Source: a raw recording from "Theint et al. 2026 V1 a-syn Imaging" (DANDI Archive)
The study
Lewy body dementias involve alpha-synuclein aggregates in cortical neurons. The authors inject primary visual cortex (V1) of Thy1-jRGECO1a mice with alpha-synuclein pre-formed fibrils, which seed aggregates, or a control solution, then image the awake mice through a cranial window over the following months.

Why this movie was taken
It is one of many recordings of spontaneous or visually evoked activity, not chosen for what it shows. Awake, head-fixed mouse 123, upper layers of V1, 2 months after injection; the file does not say whether fibrils or control were injected. Two-photon imaging of the red calcium indicator jRGECO1a, which brightens when neurons and their processes fire; it does not report aggregates. Left: fluorescence. Right: same field, rise above baseline (dF/F against each pixel's 30th percentile in this clip, black 0% to white +60%); faint flickering grain is photon noise. By protocol, gratings drifting in one of 8 directions were shown to the opposite eye for 1 s, with 3 s of gray between; onset times and directions are not in the file. A 59.6 s excerpt, 150 frames; 4 raw frames (10 Hz) averaged per frame, so 0.4 s apart. Rigidly aligned, smoothed; motion in depth remains, bleaching uncorrected. Pixels are given as 1.1 µm; no scale bar.

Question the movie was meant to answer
Which cells or regions, if any, change in fluorescence while gratings are shown, when, and how does this compare between fibril-injected and control mice?

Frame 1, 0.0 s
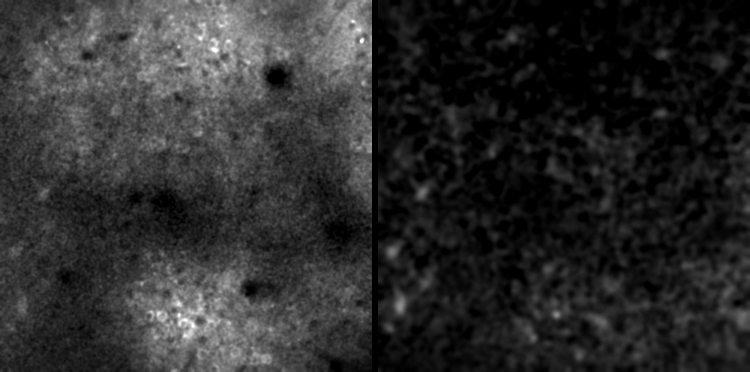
Excitatory neurons in the upper layers of this awake mouse's visual cortex are close to baseline in this frame, with little coordinated firing. jRGECO1a, driven here by the Thy1 promoter (mainly pyramidal cells in cortex), fills cytoplasm and largely spares the nucleus, so the somata that are in focus appear as small rings, clustered in two well-resolved patches. The diffuse glow between them is neuropil, the mesh of dendrites and axons. The dark round holes are probably vessels running through the plane, which carry no indicator, and the broad dim band is probably the shadow of a larger surface vessel, so activity there will be harder to detect.

When a neuron spikes, calcium enters through voltage-gated channels and binds the indicator; the signal rises quickly and, in V1 of Thy1-jRGECO1a lines, halves about 0.11-0.18 s after a grating response (PMC6181368), so most of a brief response can be gone 0.4 s later. In mouse V1, a drifting grating typically drives only those cells tuned to its direction and receptive-field position, while running and arousal change activity more broadly. Alpha-synuclein aggregates could alter this balance of excitation and inhibition, but this animal's treatment is not given.

At present the dF/F map is mostly noise, with a few weak, compact spots toward one edge that may be somata or processes with residual calcium. One frame cannot tell whether a grating is on.

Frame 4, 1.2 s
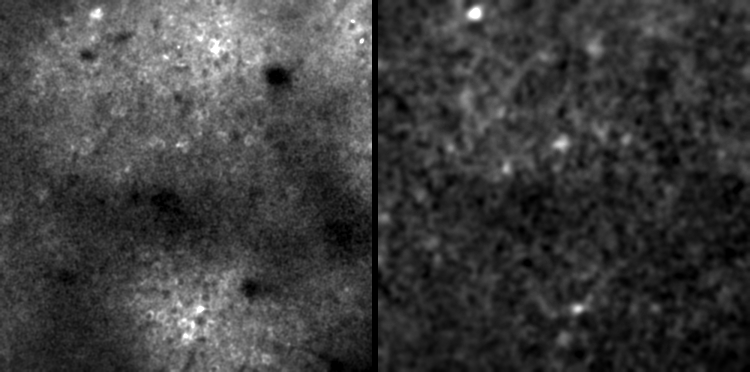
A sparse set of neurons fires, and the surrounding neuropil becomes active with them. The network is quietest at 0.4 s, when the weak spots seen at the start have gone. By 0.8 s two adjacent spots, probably somata, light up in the upper patch, and one brightens in the lower patch. At 1.2 s the lower one is still active, the upper pair has partly faded, and several cells between the patches have joined. A neuron near the upper edge goes from near baseline to the top of the dF/F scale within one 0.4 s step, which suggests a burst of spikes rather than a single one.

The diffuse rise across the neuropil, strongest above the shadowed band, probably reflects shared calcium entry in many dendrites and axons. A grating onset or an arousal shift could cause this; slight movement in depth could add to the diffuse part, but less easily explains such isolated bright cells.

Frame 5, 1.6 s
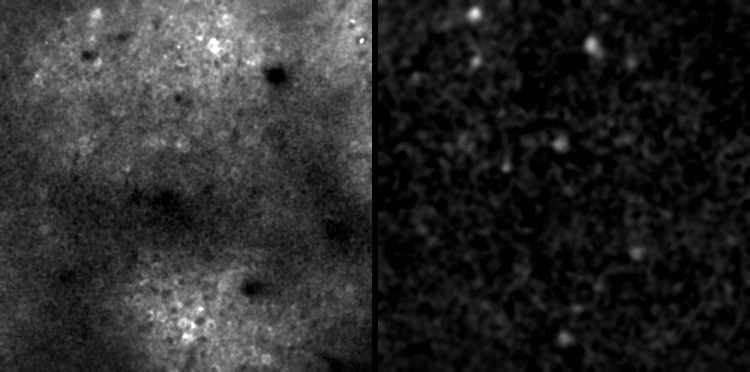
The population activity now narrows to a few neurons. The cell near the upper edge and one between the patches stay above baseline but are dimmer, as expected if firing has slowed and calcium is being cleared. A soma in the upper patch brightens, a small spot below the upper-edge cell appears, and another comes up just above the lower patch, so different cells are active at different moments, not as one synchronous burst.

The neuropil loses most of its rise across the field in a single 0.4 s step. Signals in Thy1-jRGECO1a cortex halve in under 0.2 s (PMC6181368), so a brief volley of input reaching many dendrites and axons could rise and clear this fast. The rings of resting somata keep nearly the same contrast as one step earlier, so nothing independent shows that the focus changed, although a small brain movement in depth cannot be excluded. The upper-edge cell still holds more than half its peak, longer than a single brief burst would last, so it probably went on firing.

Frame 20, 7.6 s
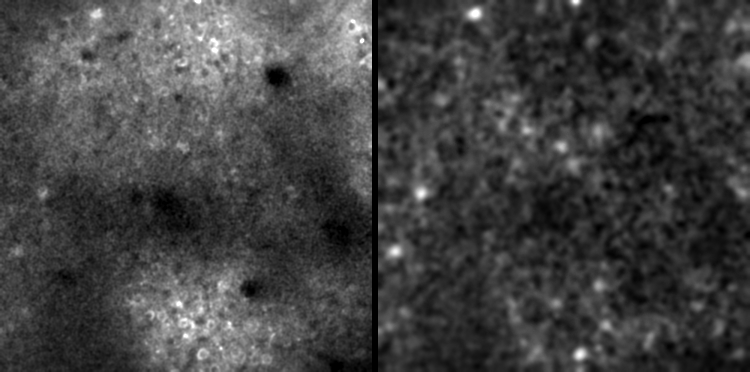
Small, changing groups of neurons fire, and several cells are recruited more than once. The upper-patch soma active at 1.6 s stays bright at 2.4 s, joined by a neighbour, while a lower-patch cell reaches the top of the scale; by 3.6 s activity has moved to other cells, including neurons near the shadowed band. The upper pair returns weakly at 5.6 s. The lower-patch cell returns at 6.4 s, exactly 4 s after its first response, with a neuron in the shadowed band dimly up beside it both times.

At 7.6 s the upper-edge cell, a neuron beside the shadowed band and one below the lower patch are bright, all three also raised at 3.6 s. Two separate groups therefore repeat at 4 s, the grating cycle, but at different points in it. Visual drive is plausible, with different cells preferring different parts of the stimulus cycle, but two occurrences could still be chance, and directional tuning need not favour repeats when direction changes.

Neuropil is higher at 3.6 and 7.6 s but nearly dark at 4.8 s, most deeply toward one corner. Input to the dendrites and axons may differ across the field; a tilt of the brain could do the same, and the frames do not separate them.

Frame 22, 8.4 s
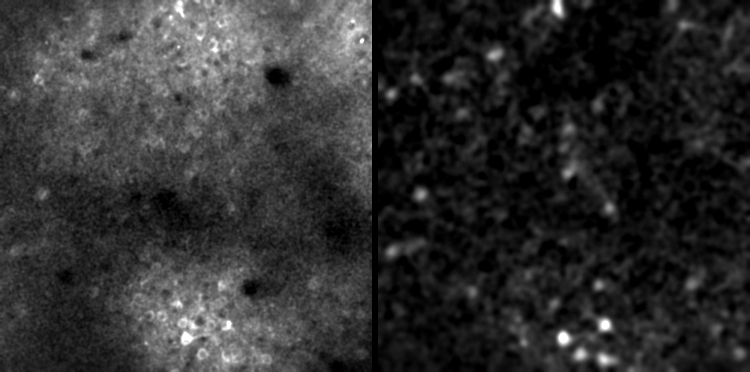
Firing concentrates in the lower patch, where neurons are recruited in overlapping sequence. The cell already bright at 7.6 s fades slightly by 8.4 s; one beside the nearby vessel peaks at 8.0 s; two others climb to the top of the scale by 8.4 s, with a fourth rising beside them. This staggered order suggests locally clustered recruitment, perhaps from shared input, rather than one synchronous burst. A neuron at the upper patch's edge also becomes very bright.

The neuron beside the shadowed band dims by 8.4 s and the upper-edge cell loses its signal over two 0.4 s steps, from about 65% to 28% to 6%. Both are well within the speed at which this indicator clears calcium once firing stops. Neuropil falls at the same time while the contrast of resting rings in both patches barely changes, so fading input to dendrites and axons is enough to explain the darkening. Against it, the brightest lower-patch cells far exceed their neighbours, favouring real firing.

A faint line joins two spots near the shadowed band, probably an active dendrite, or one newly in focus.

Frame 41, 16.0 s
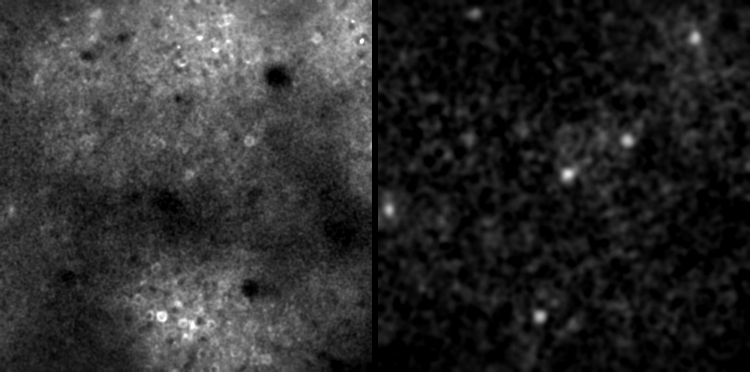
The network alternates between near-silence and sparse firing, each time with largely different cells. The lower-patch group has mostly faded by 9.6 s, leaving one of its neurons weakly bright, while the neuron beside the end of the shadowed band stays raised and cells along the upper edge are active. By 10.8 s almost nothing exceeds baseline, although ring-shaped somata are still resolved, so this silence is probably a real pause in firing.

Diffuse neuropil signal returns unevenly at 12.0 s, is higher at 13.6 s and falls again by 14.8 s. With the low at 2.8 s, the lows near 10.8 and 14.8 s begin to look spaced by whole 4 s cycles, as they would if gratings drive the neuropil and the gray screen lets it settle. At 13.2-13.6 s two neurons on the same flank become very bright together, and neither stays bright at 14.8 s.

At 16.0 s about five scattered neurons are active, including a lower-patch cell not among the group at 8.4 s. One of the spots joined by the faint line at 8.4 s is bright again without the line, so it is probably a soma firing repeatedly. Near-two-cycle spacing permits visual drive but does not establish it.

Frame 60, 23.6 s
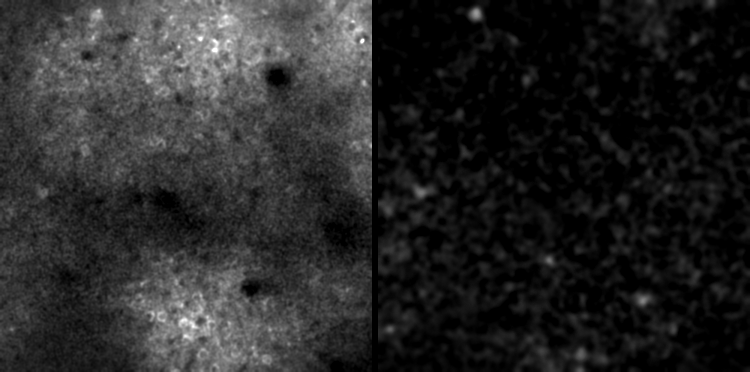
The same scattered group of neurons fires together twice, with different cells active in between. At 18.4 s a lower-patch soma saturates while a cell at the shadowed band and one on the flank above it are bright; all three are up again at 22.4 s. The lower-patch and band cells were also up together at 2.4 and 6.4 s, so all four joint responses fall at the same point of a 4 s cycle. That strengthens the case for shared visual drive; their silence near 10.4 and 14.4 s would fit tuning to particular directions. The lower-patch soma also fired once off this rhythm, at 16.0 s. The repeats at 3.6 and 7.6 s, in other cells, fall about 1.2 s later in the cycle, so cells may differ in whether they follow the grating's start, motion or end.

Two upper-patch neurons, bright with the lower-patch soma at 2.4 s, rejoin only at 22.4 s, so recruitment varies. In between, an inner-flank neuron fires at 17.2 s and an upper-patch soma at 21.2 s.

Near 20.0 and 23.6 s most cells are at baseline. The lower-patch soma remains visible as a dim ring at 23.6 s, so its silence probably reflects a real pause. The neuropil is lowest at 23.2 s, again in step with the cycle.

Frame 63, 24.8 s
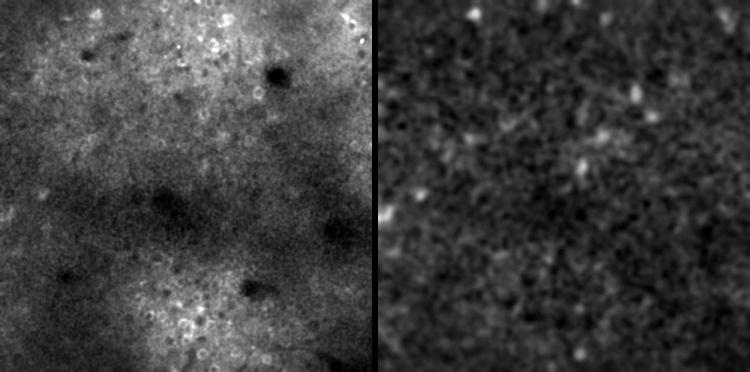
Firing resumes in a few neurons, then neuropil and many more cells brighten together. The upper-edge neuron, already raised during the lull, stays bright throughout, suggesting sustained or repeated spiking. At 24.0 s a neuron beside one end of the shadowed band and another below the lower patch jump up while the neuropil is still low, so these responses look cell-specific. With the upper-edge cell they form the trio seen near 3.6 and 7.6 s, back at nearly the same point of a 4 s cycle. The lower one holds through 24.4 s and fades by 24.8 s with its ring still resolved, as expected from calcium clearance rather than loss of focus.

At 24.8 s several neurons between the upper patch and the shadowed band, and a soma near the upper vessel, appear within one step as neuropil rises field-wide. The contrast of resting rings rises with the neuropil instead of blurring, so a shared wave of input, with these cells firing, is the simpler reading. A change of focus could still help reveal individual cells. The rise comes 2.4 s after the 22.4 s group, so it belongs to a different phase of the cycle from that group.

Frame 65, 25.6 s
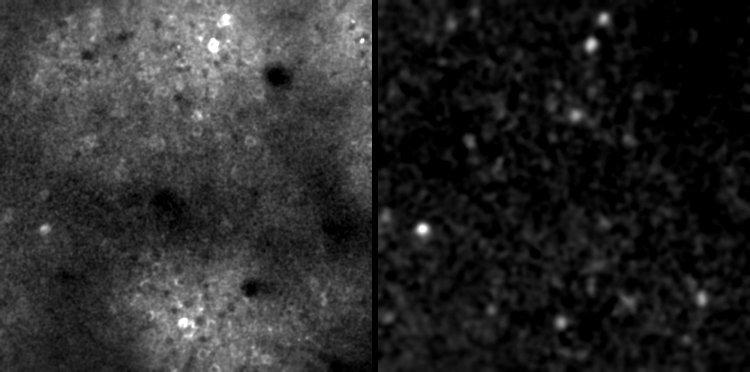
A new scattered ensemble fires, and this recruitment is plainly cell-specific. By 25.2 s a lower-patch soma and a neuron at the flank just below the shadowed band reach the top of the scale within one step, with a cell between the patches and one on the opposite flank rising too. The two upper-patch neurons, only weakly raised then, brighten by 25.6 s, so recruitment is staggered.

These cells rise while neuropil falls, and the strongest far outshine their neighbours, which favours spiking over a focus change. The same flank neuron was bright at 13.2-13.6 s, 12 s or three grating cycles earlier, so shared visual input is possible, but distant cells could also be recruited by arousal.

By 25.6 s the flank neuron is still very bright, suggesting continued spiking, while the lower-patch and between-patch cells dim, consistent with calcium clearance. The cells that appeared at 24.8 s are almost gone, also within the indicator's clearance time if they fired only briefly. Neuropil darkens most toward the upper-vessel corner, so the decline in dendritic and axonal activity is uneven, or the plane tilts slightly.

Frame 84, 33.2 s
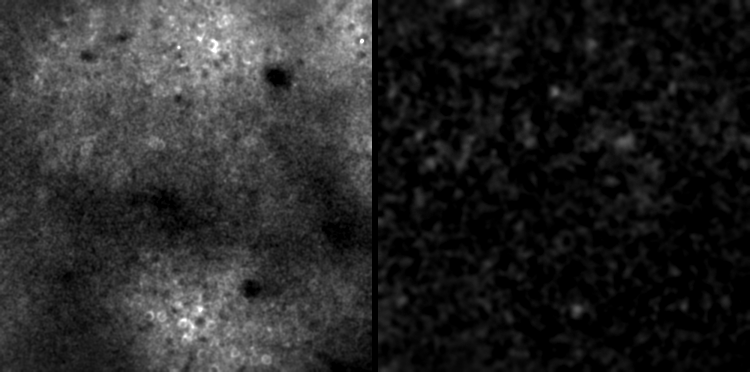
The network passes through two more bouts of scattered firing with quiet stretches around them. The 25.6 s ensemble, including its brightest flank neuron, is silent by 26.8 s. At 28.0 s a different, wider group is active: the upper-edge neuron, cells around the shadowed band, one lower-patch soma, a cell below that patch and several along one flank. Most have faded by 29.6 s, with the upper-edge neuron still weakly raised.

At 32.0 s the upper-edge neuron, the cell below the lower patch and some of the flank cells return, mostly dimmer. These are cells that fired near 3.6, 7.6 and 24.0 s, always within about 0.4 s of the same point in a 4 s cycle, which strengthens the case for visual drive. Neuropil rises each time too, as would be expected if the same input reaches many dendrites and axons.

At 30.8 s nearly the whole field drops below baseline while lower-patch rings stay visible. The low comes at the same point of the cycle as those near 2.8, 10.8 and 14.8 s, so it is probably a pause in visual drive, with any movement a smaller part. By 33.2 s only faint signals remain, one in a lower-patch soma.

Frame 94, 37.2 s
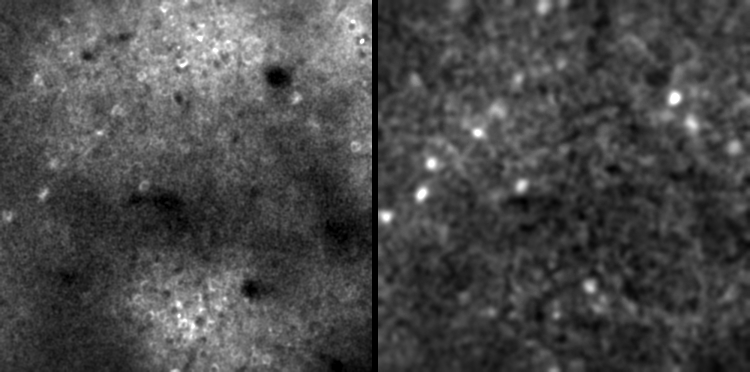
A small group of neurons fires briefly, the field goes quiet, then neuropil and many cells brighten in the strongest field-wide response so far. By 34.0 s a neuron just above the shadowed band is very bright and stays so at 34.4 s, when a flank cell at the band's end and another on the opposite flank peak. The band neuron and the flank cell were also bright together at 3.6 s. Neuropil stays low, favouring spiking; by 35.2 s these cells have dimmed, consistent with calcium clearance. An upper-flank neuron fires nearly alone at 35.6 s.

At 36.0 s almost the whole field is below baseline with lower-patch rings still resolved. The 32.0 s group does not repeat 4 s later, which is compatible with direction tuning, since the next grating may move in a direction those cells do not prefer.

At 36.4 s an upper-patch soma fires while neuropil is low. Neuropil then climbs over 0.8 s, with flank neurons rising at 36.8 s and a row of them, plus a soma beside the upper vessel, very bright at 37.2 s. A climb over several frames with staggered cells looks more like a wave of input and firing than a jump in focus, and neuropil was also high at 1.2, 13.2, 21.2 and 25.2 s, whole cycles earlier.

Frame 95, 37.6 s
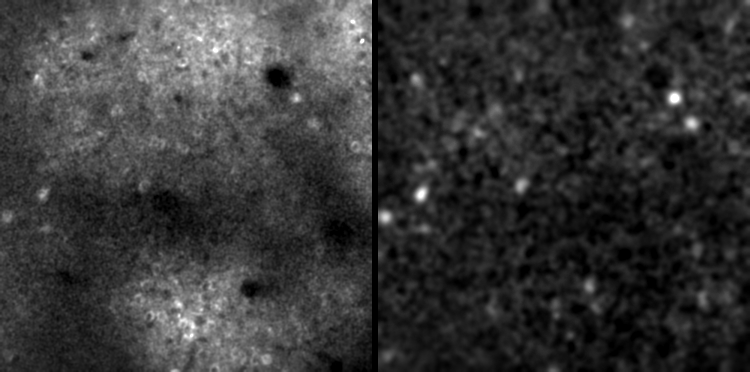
The group that lit up at 37.2 s now separates into neurons that keep firing and neurons that have stopped. Neuropil falls across the field but keeps about half its rise. The soma beside the upper vessel stays near the top of the scale with its neighbour still bright, and the two flank neurons nearest the shadowed band also persist. Holding their signal while the surroundings darken favours continued spiking in these cells.

The two flank neurons farther up the row fade strongly, one from about 70% above baseline to 30%, and a spot at the upper edge is lost. In this mouse line the indicator signal halves in under 0.2 s (PMC6181368), so a burst that ended soon after 37.2 s explains this without any loss of focus. The cell at the band's edge and one in the lower patch dim more moderately, consistent with slower or still-continuing activity. Neuropil and these cells peaked together at the point of the 4 s cycle where neuropil had also been high in several earlier cycles, so a grating response is plausible, though no onset time confirms it.

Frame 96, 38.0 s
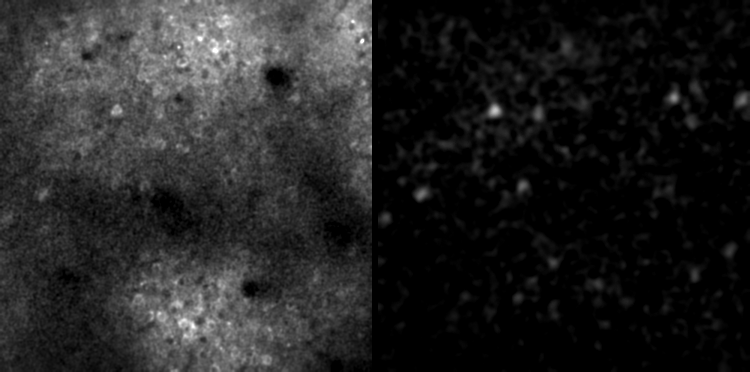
A neuron between the upper patch and the shadowed band now fires again as most of the previous group dims. Its position was already raised at 36.8-37.2 s and had faded at 37.6 s; it now brightens within one 0.4 s step while the surrounding neuropil darkens, so a second burst of spikes is likelier than a general gain in focus. A weaker neighbour toward the upper patch rises with it, as does a spot at the opposite edge; shared input is possible, but three cells cannot show it.

The two flank neurons near the band lose much of their signal; one remains clearly detectable, the other only as a trace, and the cell at the band's edge persists. The soma beside the upper vessel falls from about 85% above baseline to about 30%, and its ring becomes hard to see. All of these losses fit the end of firing, because Thy1-jRGECO1a signals halve in under 0.2 s. Neuropil is now near or below baseline over most of the field as the cycle moves toward its usual low. At one frame per 0.4 s these falls are too sparsely sampled to give decay times.

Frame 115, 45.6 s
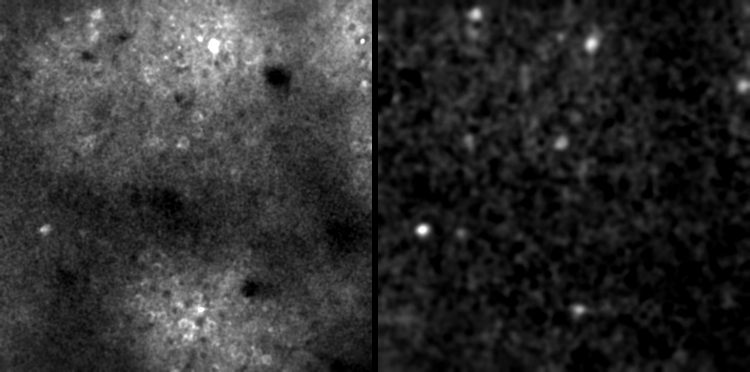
The network goes from apparent near-silence through isolated firing to a scattered ensemble. An upper-patch soma is still bright at 38.8 s, but by 39.2 s almost the whole field has dropped below baseline while somatic rings stay resolved, again at the low point of the 4 s cycle, so much of this is probably a real pause in input. Signal is still low and uneven at 40.4 s.

At 41.6 s one neuron at the upper patch's outer margin becomes very bright almost alone. It is near baseline at 43.2 s and faint again at 44.4 s, when a cell at the far flank edge is bright. Single cells that far outshine their surroundings suggest bursts of spikes.

By 45.6 s an upper-patch soma, an upper-edge cell, a flank neuron just below the shadowed band and, more weakly, between-patch and lower-patch cells are active. Neuropil is only modestly raised, favouring spiking in the brightest. The flank and upper-edge neurons, with weak activity at a lower-patch soma, were active together at 13.2-13.6 s, 32 s or eight grating cycles earlier, when a fixed order of eight directions would show the same one. The flank and upper-patch neurons also fired at 25.6 s, so they do not answer to one direction only. The bright 41.6 s neuron does not clearly repeat 4 s later.

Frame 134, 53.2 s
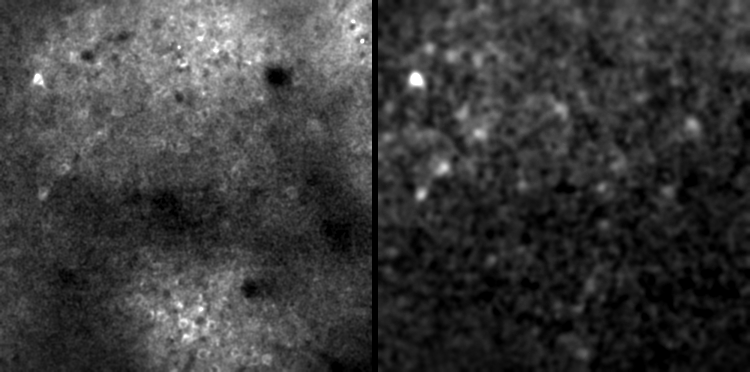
The network drops out of the 45.6 s ensemble, fires in small groups and isolated cells, then a scattered group brightens at 53.2 s. By 46.8 s that ensemble has almost vanished and neuropil is dark while lower-patch rings stay resolved. At 47.6 s the neuron just above the shadowed band, flank cells and one on the opposite flank are bright, much as at 34.4 s. The upper-edge neuron is bright again at 48.0 s, suggesting renewed spiking. The 45.6 s ensemble does not clearly repeat at 49.6 s, one grating cycle on, as could happen if the next direction differs.

At 50.8 s one neuron below the upper patch fires almost alone against dark neuropil, so its response looks cell-specific. At 51.2 s the neuron above the band returns even more strongly with flank cells and one beyond the lower-patch vessel, largely the group of 3.6 and 34.4 s. Near-silence follows at 52.0 s.

By 53.2 s the upper-flank neuron, only faint at 46.8 and 52.0 s, saturates. It was already resolved during the quiet frames, so a burst of spikes is likelier than refocusing. Two cells at the band's end and several dimmer ones rise with the neuropil, at the same point of the 4 s cycle as at 37.2 s, so shared visual drive is the likelier explanation.

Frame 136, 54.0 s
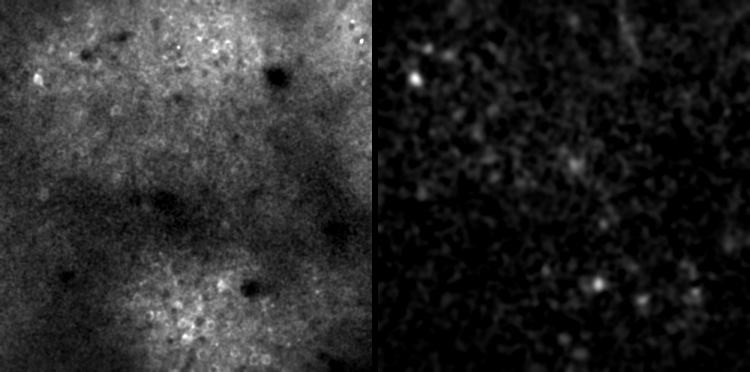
Activity passes from the upper flank toward the lower patch as the neuropil response subsides. The upper-flank neuron stays near the top of the scale through 53.6 s and is smaller and dimmer, yet still bright, at 54.0 s, consistent with calcium clearance after the burst I inferred.

By 53.6 s the two cells at the band's end fade, while a soma beside a small upper vessel and another farther inside the flank become very bright. The inner one lies where a cell fired at 36.8 and 38.0 s. Both fall to roughly a third of that level one step later, with the inner cell's ring still faintly visible. That is an ordinary rate for this indicator once spiking stops, so both probably fired one brief burst.

At 54.0 s a soma beside the lower-patch vessel lights up against darkening neuropil, with weaker cells beyond the vessel and one between the patches. The vessel-side soma, which also fired at 8.0 s, outshines its neighbours, favouring spiking; the weaker cells may be firing at lower rates. A faint line near the upper vessel may be a dendrite or a shifted edge.

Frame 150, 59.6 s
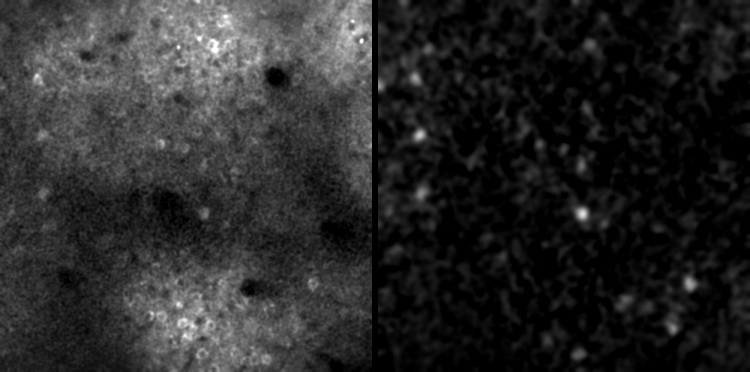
The network goes from apparent silence through a brief, strong flank response and ends in a new scattered ensemble. At 54.8 s almost everything is at baseline, and at 56.0 s a flank neuron at the band's end is nearly alone. At 56.8 s the soma beside the upper vessel reappears as neuropil rises.

At 57.2 s a neuron between the patches and one on the flank just below the band saturate, and by 57.6 s an inner-flank neuron joins them at the top of the scale, all far above the neuropil, favouring spike bursts. These three, and a weaker cell on the opposite flank, were active together at 25.2-25.6 s, exactly 32 s or eight grating cycles earlier; the lower-patch soma and upper pair of that time do not return. This partial return is good evidence that a repeated stimulus recruits a recurring ensemble. By 58.4 s the field is almost dark, at the usual low of the 4 s cycle.

At 59.2 s a flank neuron gives one of the strongest responses of the clip, more than doubling over baseline, with the neuron above the band, as at 51.2 s. At 59.6 s these fade while a neuron in the shadowed band and several beyond the lower vessel are active against dark neuropil, suggesting cell-specific firing. Without onset times, tuning remains unproven, and the unknown treatment precludes any fibril comparison.

